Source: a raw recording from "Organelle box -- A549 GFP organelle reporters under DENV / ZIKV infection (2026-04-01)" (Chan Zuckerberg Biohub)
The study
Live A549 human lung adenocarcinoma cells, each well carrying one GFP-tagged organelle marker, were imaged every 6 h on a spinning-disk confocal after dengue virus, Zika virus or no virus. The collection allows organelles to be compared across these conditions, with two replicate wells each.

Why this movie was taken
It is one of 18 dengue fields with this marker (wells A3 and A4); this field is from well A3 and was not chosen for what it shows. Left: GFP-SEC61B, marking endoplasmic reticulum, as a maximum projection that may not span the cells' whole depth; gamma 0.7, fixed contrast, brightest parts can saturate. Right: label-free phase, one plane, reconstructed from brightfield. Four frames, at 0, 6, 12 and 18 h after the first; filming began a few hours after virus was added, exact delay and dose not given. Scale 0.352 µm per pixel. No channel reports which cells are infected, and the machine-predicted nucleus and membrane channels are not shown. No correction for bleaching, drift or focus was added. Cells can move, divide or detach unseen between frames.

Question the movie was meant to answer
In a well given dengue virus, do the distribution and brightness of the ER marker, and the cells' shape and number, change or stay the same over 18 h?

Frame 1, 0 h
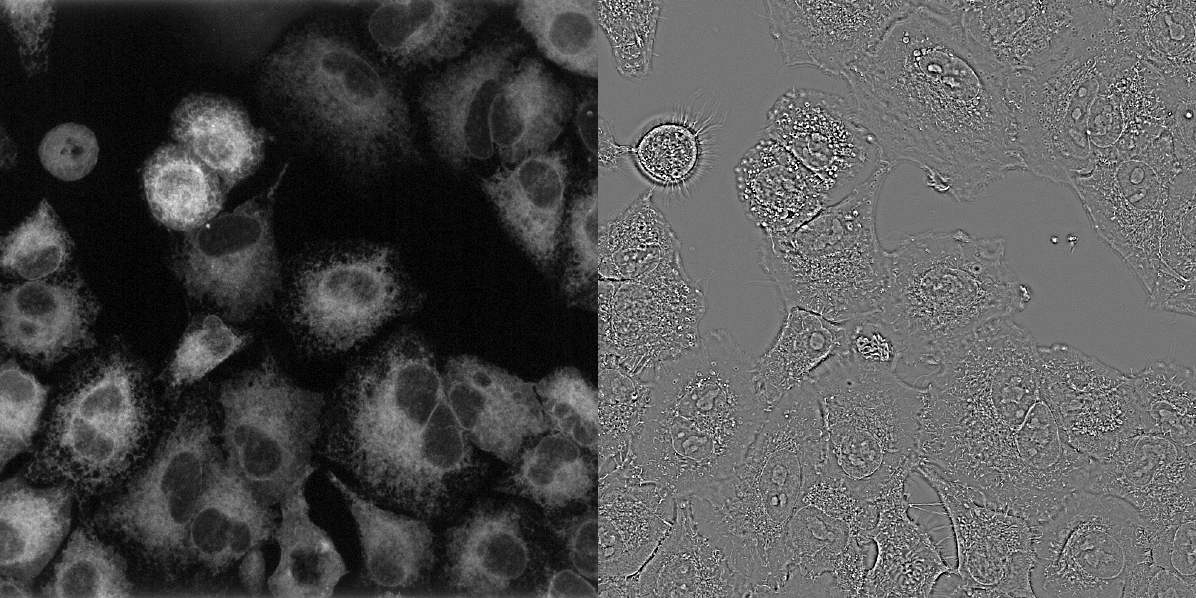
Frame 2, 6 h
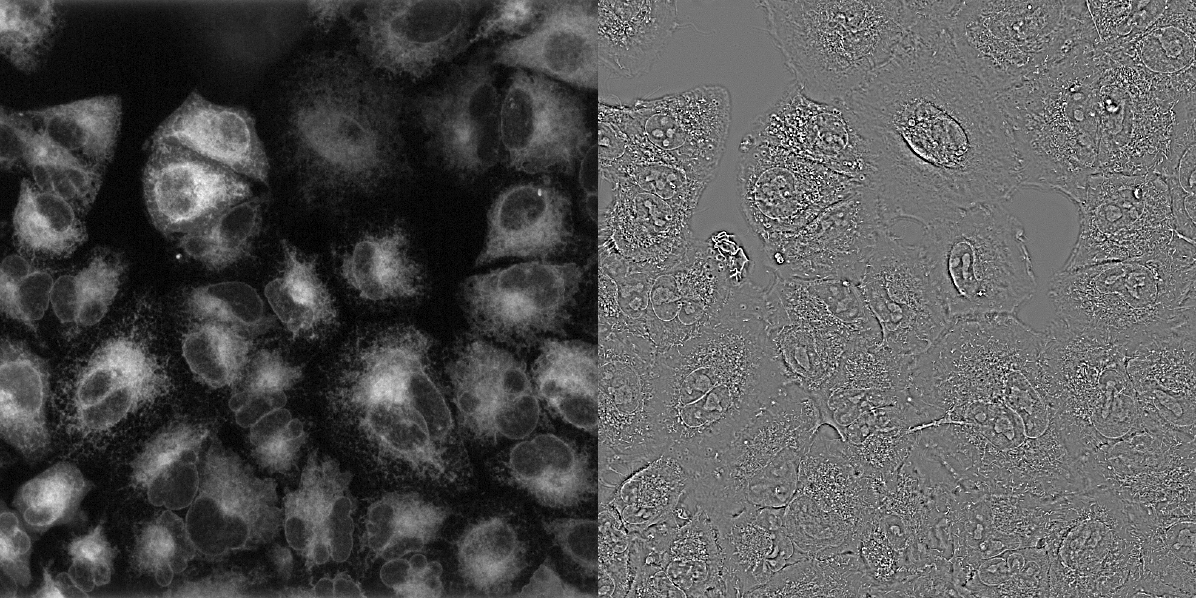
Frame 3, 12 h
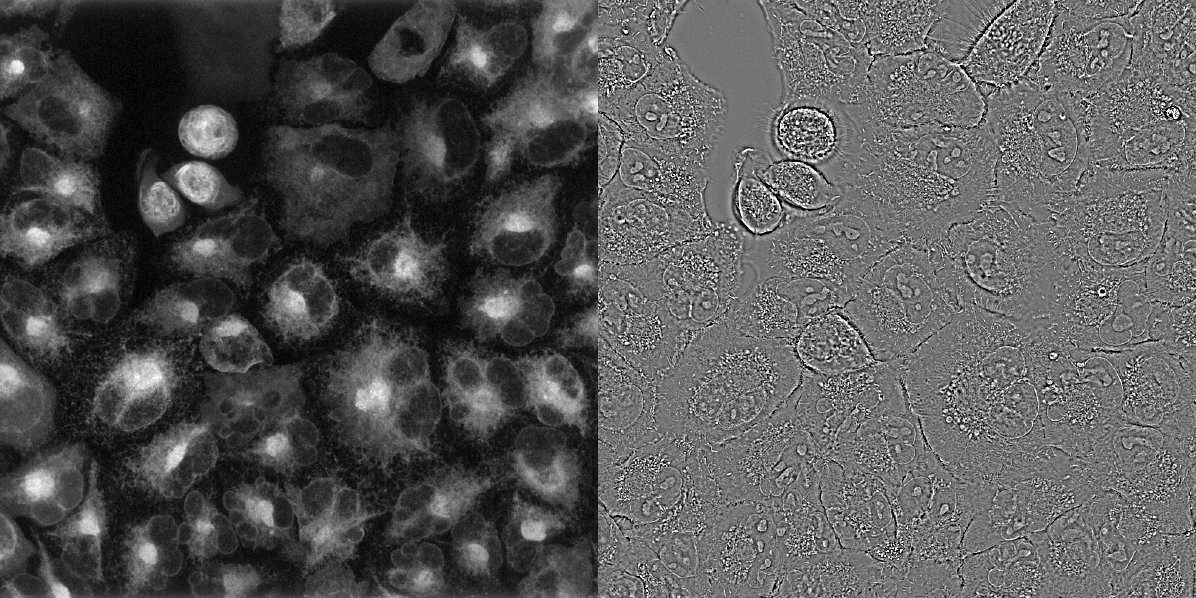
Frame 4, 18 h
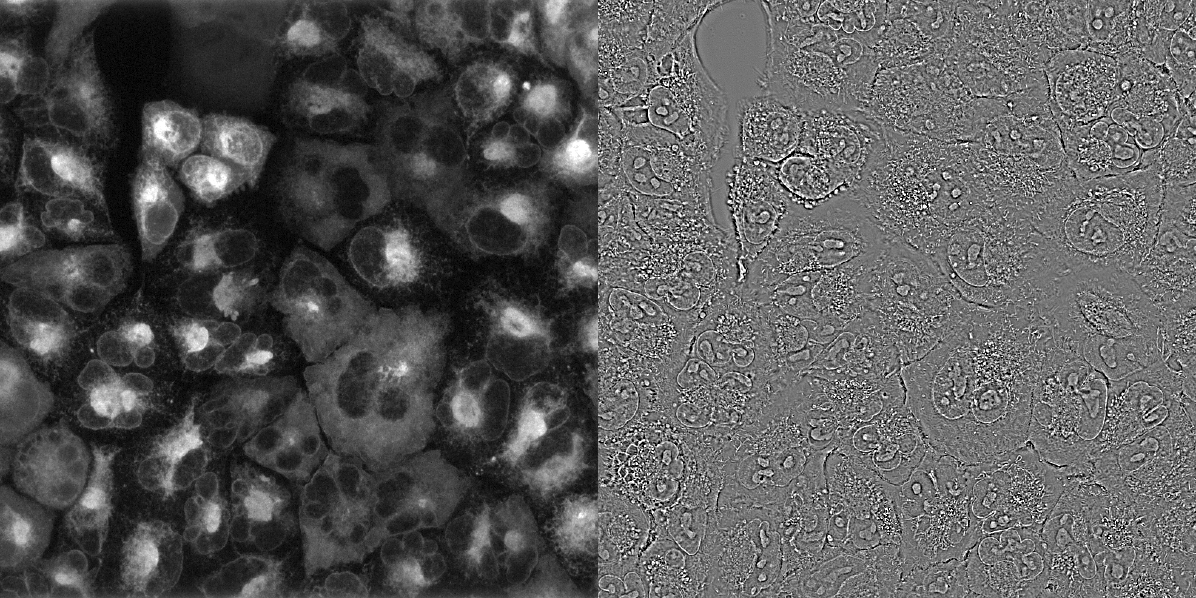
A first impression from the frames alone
The compact ER body breaks up as the marker becomes even, and one neighbour may be caught halfway. Seen: at 12 h the central cell has one large perinuclear ER body and a lacy edge. At 18 h apparently the same cell is even to a sharp border, and its body is reduced to a small string of bright fragments. The touching neighbour is also nearly even, but still has thin nuclear rims and one small bright focus. Inference: the body may be disassembled and its membrane or marker redistributed, so the even state would be a collapse of the body and not a separate expression pattern. If infection causes the bodies, this could be a late stage of it. Other readings are ER fragmentation, sheet expansion, stress, or marker cleavage. A 6 h interval hides the order of body loss, lace loss and rim loss.

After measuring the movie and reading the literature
Dense ER clump shrinks as marker fills cell
In two touching cells of one dengue-treated field, a bright clump of endoplasmic reticulum beside the nucleus shrank within 6 hours while the marker filled in towards the cell edge, but an automatic count found shrinking clumps no more often in dengue-treated than in untreated wells, so neither the virus nor a break-up mechanism is shown.

The test that would tie this event to dengue could not be done: there is no infection reporter, and the only count across conditions came out against a link. Bright perinuclear spots halved between 12 and 18 h in 16 of 73 cases in three dengue movies and 11 of 33 in two uninfected movies; halving with filled surroundings was 4 of 73 and 3 of 33. That count follows places rather than cells and missed the filling in the central cell, so it is weak, but it gives no support.

What is seen is narrower. Flaviviruses are known to gather host ER into dense bodies beside the nucleus (PMC10754076), and dense bodies appear in this dengue-treated well. Of three cells measured by hand from 12 to 18 h, two changed. In the central binucleate cell the bright body fell from 27% to 9% of the displayed signal, and the darkest tenth of the edge tripled; its touching neighbour went from 34% to 11%. An adjacent cell in the same frames did the opposite, its body growing from 34% to 58%. This makes field-wide focus, bleaching or display scaling unlikely. The surviving fragment was as bright as before, so the body got smaller rather than dimmer.

The words 'lace loss' go too far. Absolute fine texture at the central cell's edge was about 19 before and after, and in patches fell only about a fifth, while the floor rose strongly. An even signal was added over a texture that may persist. The movie shows a maximum projection: a thicker cell would fill the gaps, and summed projection is not total marker, so projection could have produced part of the filling and conservation is unproven. It does not readily explain the smaller body.

By eye there is one probable similar cell in each of two other dengue movies, one partial Zika case, and none in two uninfected movies.

The proposed mechanism, that evenness is the collapse of the body, cannot be decided. Some cells are even or smooth with large bodies, and one is even at both 12 and 18 h with no large body seen before. Smooth cells also exist at the start and in controls. Dark nuclei argue against free GFP, but not against a larger cytosolic form, vesicles or sheets. Rearranged nuclei keep a hidden division-related change possible, and one snapshot cannot call the neighbour 'halfway'.

Beyond PMC10754076, what might be new is partial shrinkage of a formed body with even filling, in a few cells. The passages I read do not describe it; my search was limited. Imaging every 5-10 min with the 3D stack, a luminal marker, a viral stain and photobleaching would decide.

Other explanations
1. Projection or cell-shape effect plus cell-cycle change: about 25%. A crowding or rounding cell is thicker, so a maximum projection fills gaps between tubules; mitotic ER also changes form (PMC5021524, PMC13337110, abstracts). For: absolute texture nearly unchanged under a raised floor, rearranged nuclei, field becoming confluent, smooth mitotic or freshly divided-looking control cells. Against: the bright body itself shrinks, which filling alone would not cause; the adjacent comparison cell did not fill in; the cell is still spread and binucleate.
2. Marker rather than ER redistributes (cleavage, release or failed insertion of the tail-anchored marker, or new synthesis): about 20%. For: smooth signal to the border, weak rims, residual network under an added even pool. Against: free GFP should enter nuclei (established knowledge), but nuclear-area signal went 105 -> 92. A larger cytosolic form is not excluded.
3. Different cell moved in, overlap, or part of the body out of view: about 10%. For: 6 h gap, rearranged nuclei. Against: matching place, phase border and nuclear pair.
4. Ordinary turnover of bright perinuclear ER unrelated to virus: about 10%. For: 11 of 33 control bright spots also halve by the automatic count. Against: by eye the controls have no comparably dense bodies.
5. Static expression class: low, since this cell was lacy at 0-12 h; but smooth cells exist at 0 h and in controls (patch texture 0.059 and 0.074), so evenness alone is not a sign of infection.

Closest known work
Nearest: PMC10754076 (opened, passages only): Zika and dengue gather about half of host ER into perinuclear main replication compartments; live imaging of Zika to about 28 h shows growth and merging, and division is rarely recorded. Same: perinuclear ER bodies forming. Differs, and all that is left as possibly new: shrinkage of a formed body with even filling of the cytoplasm, seen in a few cells; not in the passages read.
PMC9640912 (opened, passages): live dengue ER reporter; perinuclear ER signal rises over about 20 h; no later fall in the passages read.
PMC11915877 (opened, passages): JEV NS1 concentrates ER; dispersed compartments in vimentin-knockout cells, not a late conversion.
PMC7708840 (opened, passages): Zika, Sec61beta-GFP and a luminal marker, dense central ER; fixed at 48 h, no time course.
PMC2668765 (abstract): reversible ER fission in neurons without virus.
PMC5021524 (abstract): atlastin/reticulon imbalance fragments ER; sheets in mitosis.

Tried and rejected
Automatic even-area map: misses most cells even by eye; not used for either side. Automatic body share of field signal, 0 to 18 h: main 10% -> 30%, A3 second field 16 -> 22, A4 12 -> 24, Zika 12 -> 11, uninfected 8 -> 8 and 13 -> 7; it fits body growth in dengue wells but counts ordinary ER, and gives no field-wide collapse. Place-following count: no dengue excess at 12-18 h; at 6-12 h halved 13 of 55 dengue, 5 of 7 Zika, 7 of 24 uninfected, and halved with filling 3 of 55, 0 of 7, 4 of 24, again no excess; cell movement confounds it. Many spots gained filled surroundings while keeping the body, in all conditions. Saturation in the central cell: none. Field-wide drift, focus, bleaching or display scaling: unlikely, because the adjacent comparison cell changed the other way. My earlier claims that lace loss and marker conservation were shown are withdrawn.

